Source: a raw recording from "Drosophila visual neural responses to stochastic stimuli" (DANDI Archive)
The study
The authors alter ion channel expression in single cell types of the Drosophila motion-detection circuit to ask how input timing sets the speed tuning of motion detection. Direction-selective T4 cells (light edges) receive excitation from Mi1 and Tm3 and inhibition from Mi4 and CT1.

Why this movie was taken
It is part of a collection of Mi1 recordings in control flies and flies with channel knockdowns. This living female carries RNAi against the calcium channel cacophony in Mi1. Two-photon imaging (930 nm) of the optic lobe shows GCaMP6f in Mi1, brighter when calcium rises. One grayscale panel; scale not recorded; no structure is labelled. The clip is an excerpt, 0 to 59.69 s, 195 frames, each averaging 4 raw frames (about 0.31 s per frame, taking the stated 13 Hz rate; the series header says 3 Hz, taken to be an error). Averaging hides faster changes. Visual stimuli were used in the session, but what was shown during this clip is not stored. Horizontal stripes or uniform flicker are probably stray light. Frames appear already motion-corrected, so jumps or black margins may occur; bleaching is uncorrected. Contrast is fixed within this movie but not comparable between movies; the picture may be rotated or mirrored.

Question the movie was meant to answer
How does calcium in Mi1 neurons with cacophony knockdown behave over time during a visual stimulation session, and where in the field does it change, if at all?

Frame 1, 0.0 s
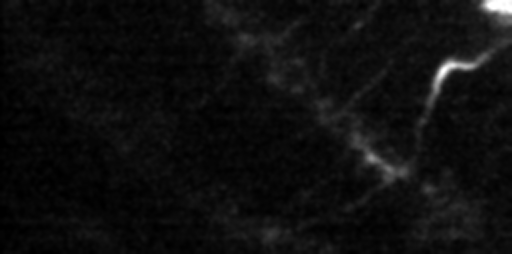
Mi1 neurons are columnar cells of the fly's medulla, roughly one per point in visual space. Each has a cell body in the outer cortex and a fibre that enters the neuropil and carries arbors in layers M1, M5 and M9-10. In other work, Mi1 depolarises to light increments in a graded way, as brightening relieves inhibition from L1, and its deep terminals excite T4 through acetylcholine. Voltage-gated calcium channels convert that depolarisation into calcium and transmitter release. Cacophony is the main presynaptic one, so its knockdown should change the size or timing of calcium signals; residual cacophony or other channels could still carry some.

In this first frame GCaMP6f is dim in most processes. Arbors form a patchy band, probably one medulla layer, crossed by thin fibres along the column axis. The strongest arbor signal is a short branched stretch where a fibre continues to the far side, and fainter patches there may be a deeper layer. A very bright body, probably a soma, and a bent neurite near it stand out. High expression, or chronically raised calcium in an unhealthy cell, could explain this, and one frame cannot separate either from activity. This is the starting level for judging later changes.

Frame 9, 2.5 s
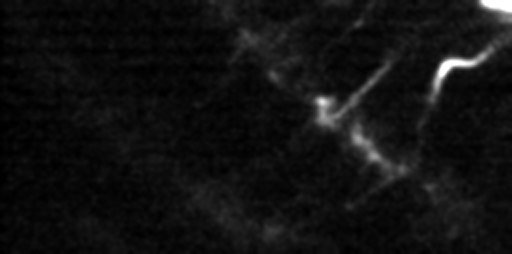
One Mi1 column has probably raised its calcium: its arbor and the fibre entering it were faint at 0.3 s, clearly brighter by 0.9 s, and at 2.5 s about four to five times as bright as at 0.3 s. A rise along both fibre and arbor suits graded depolarisation spreading through one cell. If it is calcium, some entry survives the cacophony knockdown, through leftover cacophony, other channels or internal stores. Faint stripes cross these frames; if they are stimulus light, a local brightening in this column's receptive field would explain the rise.

The adjacent column's arbor nearly doubles by 2.2 s, so the change may not be confined to one cell. The arbor beyond it fades by 1.2 to 1.5 s and recovers by 2.2 s, and the lower part of the bent neurite fades and returns with it, which suggests that the tissue shifted in depth rather than that calcium fell. Movement could also have brought the first column into focus, but it stays bright through that fall and recovery, which modestly favours a real calcium change. The deeper patches, where T4 would be contacted, gain only slightly and late.

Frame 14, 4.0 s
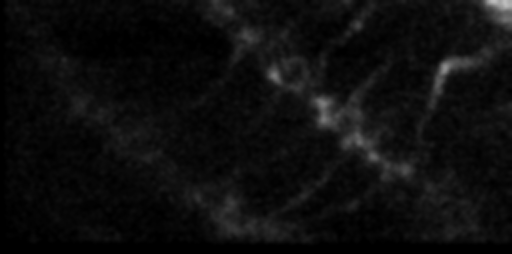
The fly's medulla probably moved through the imaging plane here, so most of the change reflects which parts of the Mi1 cells are in focus rather than calcium. The bright soma and bent neurite dim by 4.0 s, and the first column's fibre fades from about 3.1 s. Meanwhile a neighbouring column gains a ring-shaped arbor, and thin fibres become visible between the arbor layer and the deeper band, which fills in along its length. Opposite changes in separate cells, with new outlines appearing and a black correction margin along one edge, fit tissue movement better than a shared response.

The faint stripes, present from the start, vanish at about 3.1 s, just as these changes begin. If they are stimulus light, the first column's fading could also be the end of a light-driven depolarisation, and the deep band's gain could include a response of the terminals to the light's end. Movement timed to the stimulus would look the same, so the calcium reading at 2.5 s stays open.

The new view does support the anatomy, since fibres linking the two bands suit Mi1 axons descending, probably from M5 to M9-10, where they would contact T4.

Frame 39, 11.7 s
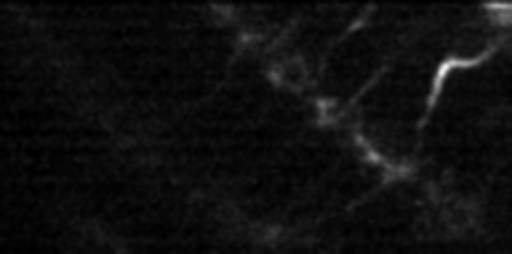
The Mi1 cells show no clear shared calcium response here; tissue movement again explains most of the change. Up to 8.0 s the layer arbors, bent neurite and deeper band stay bright or gain signal, and several axons can be followed between the layers. By 9.2 s most of them dim together, which could suggest a shared calcium fall. However, one column's arbor and descending axon stay bright then, and the ring-shaped arbor is clear at 10.5 s while its neighbours are weak, so neither bleaching nor one uniform response fits.

By 11.7 s the bent neurite is at its brightest and some arbors recover, but the deeper band and one axon leading to it have nearly vanished. Correction margins have moved to the opposite edge, confirming displacement. Lower calcium in the deep terminals could add to this, but losing the axon's outline favours focus. Faint stripes from about 8 s may be stimulus light, so a response at its onset remains possible but unproven.

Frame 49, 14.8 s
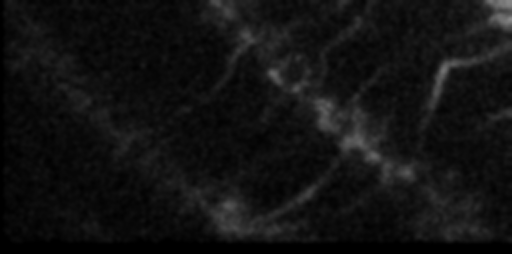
The Mi1 cells mostly come back into a plane seen earlier, rather than responding together. Most arbors are weak at 12.3 s while the bent neurite stays bright. By 13.2 s the arbors and their fibres have regained signal, and by 13.8 s the deeper band is continuous again as the bent neurite dims. One descending axon fades while its neighbour's becomes traceable; such an exchange between cells, with the correction margin back on the opposite edge, fits tissue movement. This strengthens the view that the deep terminals were out of focus at 11.7 s, not emptied of calcium.

The stripes that began near 8 s stop at about 12.9 s, just before the deep band refills, as also happened after 3.1 s. If they are stimulus light, the movement may be tied to it, and a calcium rise in the terminals once the light ends could be hidden within it.

At 14.8 s one Mi1 axon can be followed from its layer arbor to a terminal patch in the deeper band. Axon, patch and arbor are all brighter than at 14.2 s, while more distant parts of the band change little. A calcium rise in that single cell is possible, but its axon lying better in the plane explains it equally well.

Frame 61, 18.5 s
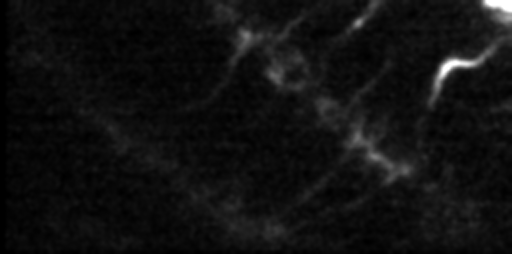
The bright soma and its bent neurite gain the most signal here, but probably because tissue movement brings them into the imaging plane rather than because that cell's calcium rises. The neurite is weakest at about 15.7 to 16.0 s and, after a small dip at 16.9 s, brightens to 18.5 s as the soma does. Its bend becomes more rounded, and only the part near the soma gains strongly while the lower stretch fades after 17.2 s.

The arbors of several columns gain together between 16.9 and 17.5 s, by about a third to two-thirds. This could be a brief shared calcium rise, but the space between the cells brightens too, so a focus or brightness change is as likely. The deep terminals hold their signal until about 17.8 s, when stripes return, and then weaken as they did after the stripes began near 8 s. If the stripes are stimulus light, either the medulla moves with the stimulus or calcium in the deep terminals falls during it; this view cannot tell which.

At 17.2 s the neurite can be followed almost to the layer arbors, so it is probably an Mi1 cell-body fibre entering its column. The axon prominent at 14.8 s weakens by 16.9 s, returns from 17.2 to 17.8 s, and fades again while its neighbour becomes traceable.

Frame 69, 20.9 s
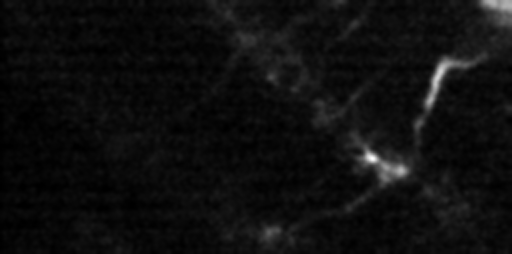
One Mi1 cell now lies almost whole in the imaging plane, and its calcium has possibly risen as well. Between 20.3 and 20.9 s its layer arbor roughly doubles in brightness, and the axon leaving the arbor and a compact terminal patch in the deeper band become clear. The lower part of the bent neurite gains signal too, reaching nearly to this arbor, which strengthens the idea that it is this cell's cell-body fibre.

A depolarised Mi1 could brighten along its arbor, axon and terminal together, and the other arbors and the rest of the deep band do not follow. But the soma dims and the bend sharpens, so movement may account for part of the gain. This is not the column whose axon stood out at 14.8 s, but its neighbour.

Earlier, at about 19.1 s, the column that brightened at 2.5 s gained again: its arbor and incoming fibre about doubled within a frame, stayed up to 19.7 s, and faded by 20.6 s, while the surrounding cells kept much the same outlines. That suits a transient calcium rise. Stripes are present throughout, as they were at 2.5 s, so both cells could be responding to light in their receptive fields. Calcium reaching the T4-contacting terminals despite the knockdown remains possible, not shown.

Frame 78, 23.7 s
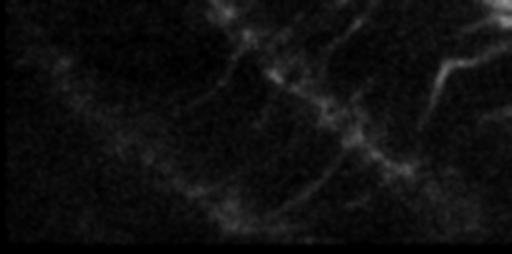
The Mi1 cell that stood out at 20.9 s loses its signal quickly, possibly because a brief calcium rise ended. By 21.5 s its arbor, axon, terminal patch and probable cell-body fibre have all dimmed, while the arbor keeps much the same outline and most neighbouring arbors change little. A drop within 0.6 s is compatible with GCaMP6f decay after a depolarisation, so this modestly strengthens the calcium reading of the last note. However, the soma dims by more than half and another neurite appears near it at the same moment, so a small depth shift could have produced the drop too.

The stripes fade out at about 23 s. From 22.8 to 23.7 s the deep terminal band fills in along its length, the arbors become more even, and a different column's axon becomes traceable from its arbor toward the deep terminals, as the earlier axon is lost. Correction margins return along the edges. This is the third time that the deep band has recovered as stripes stop. If the stripes are stimulus light, the tissue may be moving in step with it, so refocusing probably explains much of the gain, but a shared calcium rise in the T4-contacting terminals after the light ends cannot be excluded.

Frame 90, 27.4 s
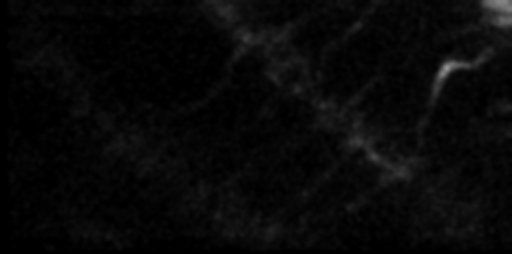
The Mi1 arbors and axons dim together late in this interval, which a shared calcium fall could explain, but the whole field darkens with them. Up to 26.2 s the bent neurite and its bend brighten while the arbors hold or gain signal, and two axons can be followed toward the deep terminals. Then, by 26.8 s, arbors, incoming fibres, axons and deep band all weaken, and by 27.4 s the deep band is almost gone.

Unlike at 11.7 s, the arbors keep their arrangement and both axons remain faintly traceable. A light decrement, hyperpolarising Mi1, could do this, with the neurite near the soma changing less. But by 27.4 s the space between the cells has darkened too and the soma has lost signal, and no stripes are visible to mark stimulus light. The correction margin also shrinks as the dimming proceeds, and a bright neurite with a weak deep band repeats an earlier focus-related pairing. Movement or a general brightness loss is therefore more likely than a calcium fall.

The second axon leaves the arbor that the bent neurite approaches, so all three may belong to one Mi1 cell.

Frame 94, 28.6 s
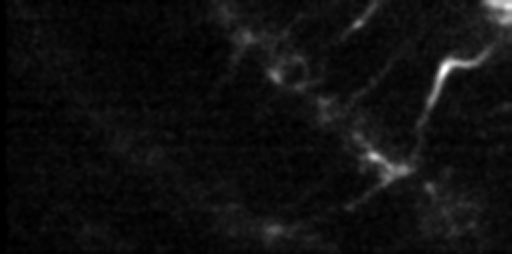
One Mi1 cell again lies almost whole in the imaging plane, and its calcium may also be rising. After a last dip at 27.7 s, the bent neurite and the arbor it approaches regain signal at 28.0 s. By 28.6 s both are much brighter, and the axon leaving that arbor runs toward a compact patch in the deep terminal band. The neurite's faint lower stretch now almost meets the arbor, strengthening the case for one cell from soma to terminals.

Faint stripes return from 28.0 s; if they are stimulus light, a light-driven depolarisation could contribute, and an incoming fibre of another column brightens too. But the ring-shaped arbor reappears, two other axons fade by 28.6 s, and the rest of the deep band stays weak, so refocusing probably explains much of the gain. The quick recovery does not settle whether calcium fell at 26.8 s. Calcium reaching the T4-contacting terminals remains possible, not shown.

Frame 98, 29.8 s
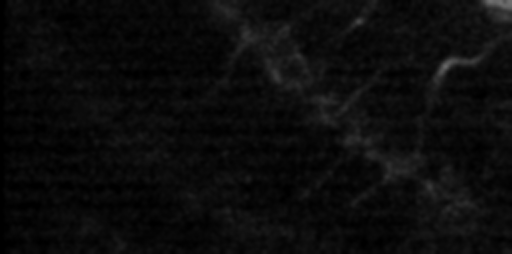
The Mi1 cell that stood out at 28.6 s loses its signal in two stages, which may have different causes. By 28.9 s its arbor and terminal patch fall by more than a third, while the soma changes little, the neurite stays bright until 29.2 s, and the surrounding cells keep much the same outlines. A depolarisation ending in the thin processes would look like this, with calcium clearing there sooner than near the soma, so the first stage modestly favours a brief calcium rise at 28.6 s. The arbor also changes outline, from compact branches to a diffuse patch, so a small shift could contribute.

The second stage is better explained by movement. Neurite and soma drop by about half between 29.5 and 29.8 s, fast for calcium in a soma, and arbors of several columns fade with them. The ring-shaped arbor holds its signal until 29.2 s before it too fades.

At 29.2 s the neurite's thin lower stretch reaches the arbor, further supporting one continuous cell. Stripes persist, so a light-driven rise in this cell remains possible, but beyond its own patch the deep terminals stay weak.

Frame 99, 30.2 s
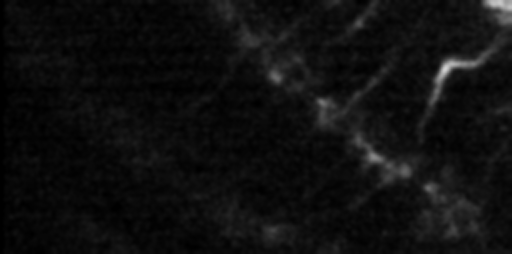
The bright Mi1 cell regains its signal within a single frame, most likely because it moved back into the imaging plane rather than because it depolarised. Its soma and bent neurite become about twice as bright and sharper, undoing the drop at 29.8 s in about 0.3 s. GCaMP6f can rise this fast, but a large fall and full return in a soma over two frames would be unusual for calcium, so this supports the movement reading of the second stage in the last note.

Arbors in several columns also brighten into compact spots, and a patch in the deep terminal band more than doubles its signal while this cell's axon gains a little. A shared light-driven depolarisation could do that, and stripes are still present. However, the other axons leaving the layer do not follow, the ring-shaped arbor gains mainly in one bright spot, and the neurite's thinnest stretch no longer reaches its arbor. Such unequal gains in soma, arbors and axons favour a changed plane, with any calcium rise in the T4-contacting terminals hidden within it.

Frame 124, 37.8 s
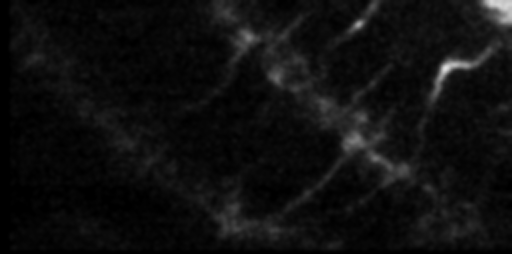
The arbors of several Mi1 columns brighten together at 31.7 s, the clearest shared rise so far, before the tissue drifts into another plane. From 31.4 to 31.7 s the arbor next to the bent neurite and its terminal patch about double, and other columns gain roughly a quarter to two-thirds. The neurite's bend brightens too, but the soma does not, and the cells keep their outlines. Stripes are present, so a brief light-driven depolarisation reaching at least one deep terminal is plausible; a small focus change remains possible. Much of the gain is lost by 32.6 s.

The stripes then stop at about 33.2 s. By 33.8 s the neurite has dimmed, the ring-shaped arbor stands out and the deep band fills in, as after each earlier end of the stripes. One axon becomes traceable from its layer arbor, and by 35.4 s it nearly reaches the deep terminals, with correction margins back along two edges. From 36.6 s the neurite recovers while the deep band persists, so the two are not strictly opposed. Refocusing probably explains most of this slow change, although calcium rising in the terminals after the light could add to it.

By 37.8 s axons of three columns are visible below the layer, supporting repeated Mi1 columns descending toward T4.

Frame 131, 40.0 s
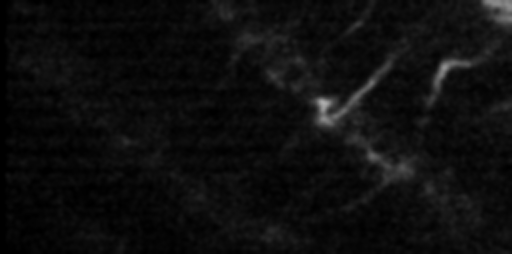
One Mi1 column gains signal along its incoming fibre and compact arbor, either because its calcium rises or because the cell enters the imaging plane. The fibre is faint at 38.5 s, clearer by 38.8 s and strongest at 40.0 s, when the arbor is about three times its starting brightness; the neighbouring arbors do not follow. A gradual rise shared by fibre and arbor suits graded depolarisation. This is the column that brightened at 2.5 and 19.1 s, again with stripes present; they return at about 38.2 s. If they are stimulus light, this cell could be responding to it through calcium entry that survives the knockdown.

However, the fibre also becomes traceable further toward the cortex, the arbor's outline sharpens, and the bent neurite and soma dim after 39.4 s, so refocusing remains possible.

The deep terminal band and the most prominent axon fade by 38.8 s, soon after the stripes return, as they did after earlier onsets. No matching rise appears in the terminals that would contact T4, so either they left the plane or their calcium fell. At 39.4 s the bent neurite meets its arbor, whose axon heads toward a small deep patch, further supporting one continuous Mi1 cell.

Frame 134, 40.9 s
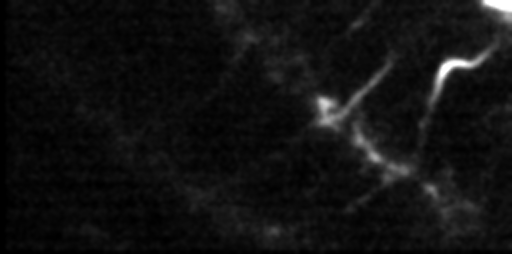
Three neighbouring Mi1 columns are bright together, including the cell with the bent neurite, so a local calcium rise is plausible, although tissue movement probably adds to it. By 40.3 s the thin lower stretch of the neurite reaches down to the arbor, and the arbor regains most of its signal. The soma and the neurite's bend gain further up to 40.9 s. A depolarised cell could brighten along its length like this, but the bend also becomes rounder, as in earlier refocusing.

The neighbouring column keeps its high signal: its compact arbor and incoming fibre are at least as bright at 40.3 and 40.9 s as at 40.0 s, although the fibre can be traced less far. The arbor between these two cells about doubles. The ring-shaped arbor stays faint, so the gain is local. Stripes are still present; light falling on adjacent points in the visual field could drive these columns together.

The recovering cell's small deep patch brightens by about half at 40.3 s and largely keeps that gain to 40.9 s, while its axon becomes traceable only near its arbor. Calcium reaching this T4-contacting terminal is therefore possible, but most of the deep band remains faint.

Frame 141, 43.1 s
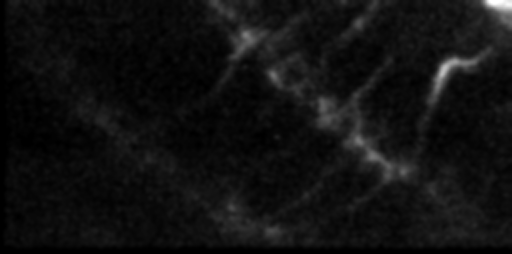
The local gain in neighbouring Mi1 columns peaks at 41.2 s and then passes to other columns over about 2 s, most likely because the medulla drifts through the imaging plane again. From 41.5 s the soma and bent neurite dim. The neighbouring column's incoming fibre and compact arbor hold until 41.8 s, then fade and lose their sharp outline by 43.1 s. Meanwhile the ring-shaped arbor returns at 42.5 s, and a more distant column's arbor and axon strengthen up to 43.1 s.

The stripes end at about 43 s. Fading calcium as a stimulus ends could contribute to the first columns' loss, and a bright edge crossing the visual field could also move calcium from column to column, since each Mi1 samples a different point. But new outlines and fibres appear beside the losses, a correction margin returns, and the deep band fills in as the bent neurite dims, repeating the earlier pairing around each end of the stripes.

By 43.1 s a thin axon runs from near the middle arbors almost to the deep patches, again fitting Mi1 output descending toward T4. The gain in those terminals starts at about 42.5 s and cannot be separated from refocusing.

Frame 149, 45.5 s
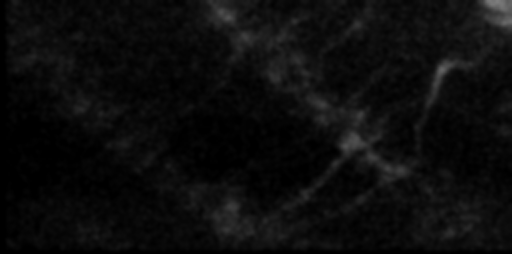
The Mi1 cells dim and partly recover over about 2 s, and movement through the imaging plane explains this better than a shared calcium fall and rise. By 44.0 s the bent neurite and the arbor it approaches are weak, while a second neurite appears beside the soma. That neurite is probably another cell's fibre, and its arrival points to a depth shift. By 45.2 s the bent neurite again reaches its brightened arbor, so depolarisation of that cell could add to the recovery, but neurite, soma and arbor dim by 45.5 s.

Two neighbouring axons, including the one leaving that arbor, meanwhile become traceable nearly to the deep terminals, and stay clear at 45.5 s. Axons that persist as their arbors and a soma fade suggest refocusing, although calcium could clear at different rates along a cell. The more distant column's axon almost vanishes and the ring-shaped arbor loses its outline. The deep terminals contacting T4 stay patchy, without a clear transient.

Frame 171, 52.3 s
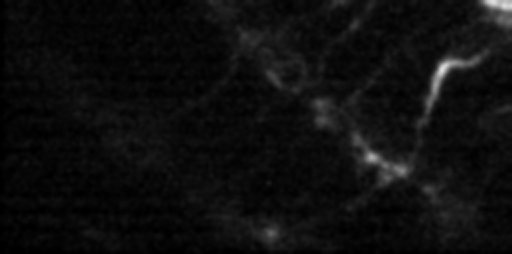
The Mi1 cells first dim together, then brighten one after another, with plausible calcium rises in two of them. At 47.7 s arbors, soma, bent neurite and deep band are all weak but keep their arrangement, so a brief shared calcium fall is possible. Stripes return at about 48.0 s, and by 48.6 s arbors, one axon and the deep band have recovered, but a second neurite beside the soma points to a depth shift.

Between 49.8 and 50.2 s the distant column's arbor and axon brighten by nearly half along a path already visible, then fade by 51.1 s, while the outlines of the other cells change little. This is better explained by a transient depolarisation than most changes so far, and the stripes leave a light-driven cause open; a small focus change is not excluded.

The bent neurite and soma strengthen from about 51 s. By 52.3 s their arbor is bright too, with a faint axon leading toward a compact deep patch, as at 20.9 and 28.6 s. The rest of the deep band has nearly vanished and the ring-shaped arbor thins, so a returning plane is likely, though all three episodes came with stripes present. Calcium reaching the T4-contacting terminal despite the knockdown remains possible.

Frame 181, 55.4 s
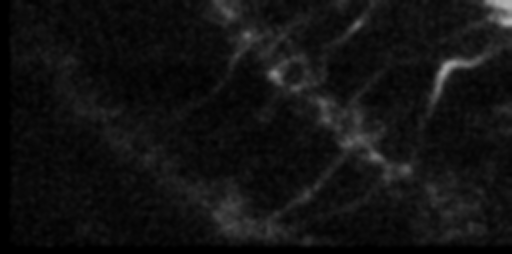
The Mi1 cell with the bent neurite gains signal briefly and then loses it as the stripes end, which suits a depolarisation ending, although movement soon follows. Its arbor peaks at 52.6 s and its neurite around 52.9 s; both stay bright at 53.2 s with the axon easy to follow, when the stripes stop. The arbor and terminal patch fall first, by 53.5 s, while the soma is still at its brightest; soma, neurite and arbor are all low by 53.8 s. Most other cells keep their outlines across that last drop, which modestly favours calcium. But the ring-shaped arbor and the distant column's arbor brighten as the cell fades, so refocusing may contribute.

After a general low at 54.5 s, the neurite and arbors partly recover and the deep terminal band fills in from 54.8 s, once more after the stripes have ended. By 55.4 s a middle column's axon runs unbroken from its arbor to the deep band, beside the first cell's fainter axon, as correction margins return. Neighbouring Mi1 axons thus reach the T4-contacting layer, but a calcium rise in their terminals after the light cannot be separated from this movement.

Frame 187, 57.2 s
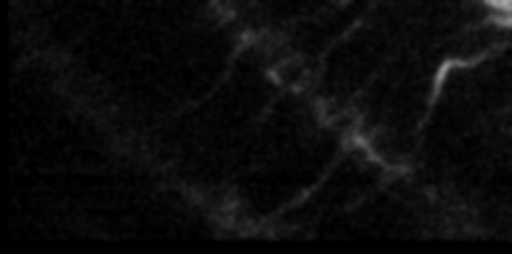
The Mi1 cells show no lasting calcium response over these 2 s; most stay near the same plane, with small, quick displacements of the tissue. Arbors and the bent neurite weaken and blur at 56.3 s, regain signal by 56.9 s, then the arbors dim again at 57.2 s. The ring-shaped arbor loses and regains its outline between neighbouring frames, which fits movement better than calcium repeatedly clearing and returning.

The middle column's axon stays traceable to the deep terminals nearly throughout, which supports the continuity seen at 55.4 s, while the first cell's axon beside it is clear at 56.0 s and almost lost at 56.3 s. The distant column's axon is longest at 56.6 s, shortens by 56.9 s, and is faint by 57.2 s.

The deep band ends weaker along most of its length as the arbors also weaken. A modest shared calcium fall in Mi1 is possible, but a depth shift is at least as likely, so the T4-contacting terminals again show no separable response.

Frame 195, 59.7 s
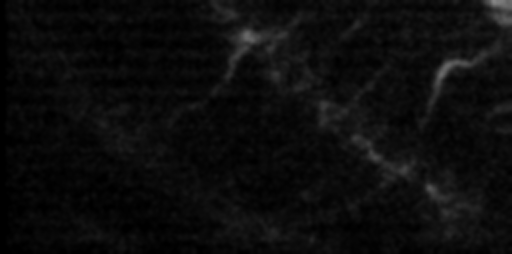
One distant Mi1 column raises its signal in both arbor and axon, but the view changes so much at the same time that refocusing is the more likely cause. Its arbor begins to gain at 58.5 s and is far brighter by 58.8 s, and by 59.4 s its axon extends toward a faint deep patch. Stripes return by 58.2 s, just before this; if they are stimulus light, depolarisation of this column could add to the gain, through calcium entry that survives the knockdown.

However, the middle column's axon fades until it is lost by 59.7 s, and most of the deep band goes with it, as after each earlier return of the stripes. An incoming fibre beside the arbors is clear from 58.2 to 59.4 s and then weakens. The bent neurite dims until 59.4 s and recovers at 59.7 s, and the correction margin shrinks, so the tissue has again changed plane, apparently in step with the stimulus.

The clip ends with local Mi1 calcium rises possible and a deep band that empties whenever stripes appear, but neither can be separated fully from movement. The effect of the cacophony knockdown cannot be judged without matched control recordings and a correction for depth.

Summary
Mi1 neurons are columnar medulla cells; in other work they depolarise to light increments and excite T4 through deep terminals. Cacophony normally admits much of the presynaptic calcium that drives release, so its knockdown could weaken or slow GCaMP6f signals. Here arbors of several columns form one layer, probably M5, and axons descend to a deeper band, probably M9-10. A bright soma's bent neurite approaches one arbor, whose axon heads for the band, probably all one cell.

The recording follows a 10 s cycle. Faint stripes, probably stimulus light, are present for about 5 s and absent for about 5 s. The deep band and its most prominent axon dim within about 1 s of each onset from 8 s on and recover around or after each end; the deep patch beside that axon averages nearly 40% dimmer during stripes. The tissue is displaced in the same cycle, so movement tied to the stimulus explains much of this. On top of it, single columns brighten for about a second or longer: one at 0.9 to 3.1, 19.1, 30.5 and 39 to 42 s, the cell with the bent neurite at 20.9, 28.6, 31.7, 41.2 and 52.6 s, and a distant column at 50.2 s.

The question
The movie answers this partly. Signal changes in time with the probable stimulus, but calcium is not proven as the cause. The deep band and descending axons change in every cycle, in step with displacement. Brief gains in individual arbors, fibres and the bent neurite differ between cycles; most of the strongest for two cells fall while stripes are present, though too few for certainty. The best calcium candidates are those where surrounding cells kept their outlines: one column at 19.1 s, several arbors at 31.7 s, and the distant column at 50.2 s. The distant column's gain at 58.8 s comes with a large change of view. The soma averages about 15% dimmer in the last third than in the first; bleaching could explain that. The knockdown's effect cannot be judged without stimulus times, a calcium-insensitive reference and matched controls.

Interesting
1. The deep band dims during stripes. This could be movement in step with the stimulus, or lower calcium in the terminals than between stripes. In one control fly (rec_15982241) both arbor and deep layers also follow a 10 s cycle, lowest during stripes and varying by about a tenth, without clear in-plane displacement in that cycle. I am confident of the cycle, not its cause here. Volumetric imaging with a red reference protein would separate them.

2. One column and the cell with the bent neurite brighten repeatedly, mostly with stripes present, and the latter's neurite, arbor and terminal patch rise together far more than neighbouring cells do. This suits single-cell depolarisation spreading to a terminal despite the knockdown, or cells that lie obliquely and enter focus whole. Confidence is moderate to low. Receptive-field mapping aligned to stimulus times would test it.

3. One arbor repeatedly looks like a ring, and one soma with its neurite far outshines the arbors. Several ring-shaped arbors appear in a control fly (rec_15982495) and bright somata in another (rec_15982241), so neither needs the knockdown as its cause. The ring may be an arbor surrounding the other processes of its column; the bright cell may express more GCaMP6f or have high resting calcium. Z-stacks and a co-expressed red protein would tell.

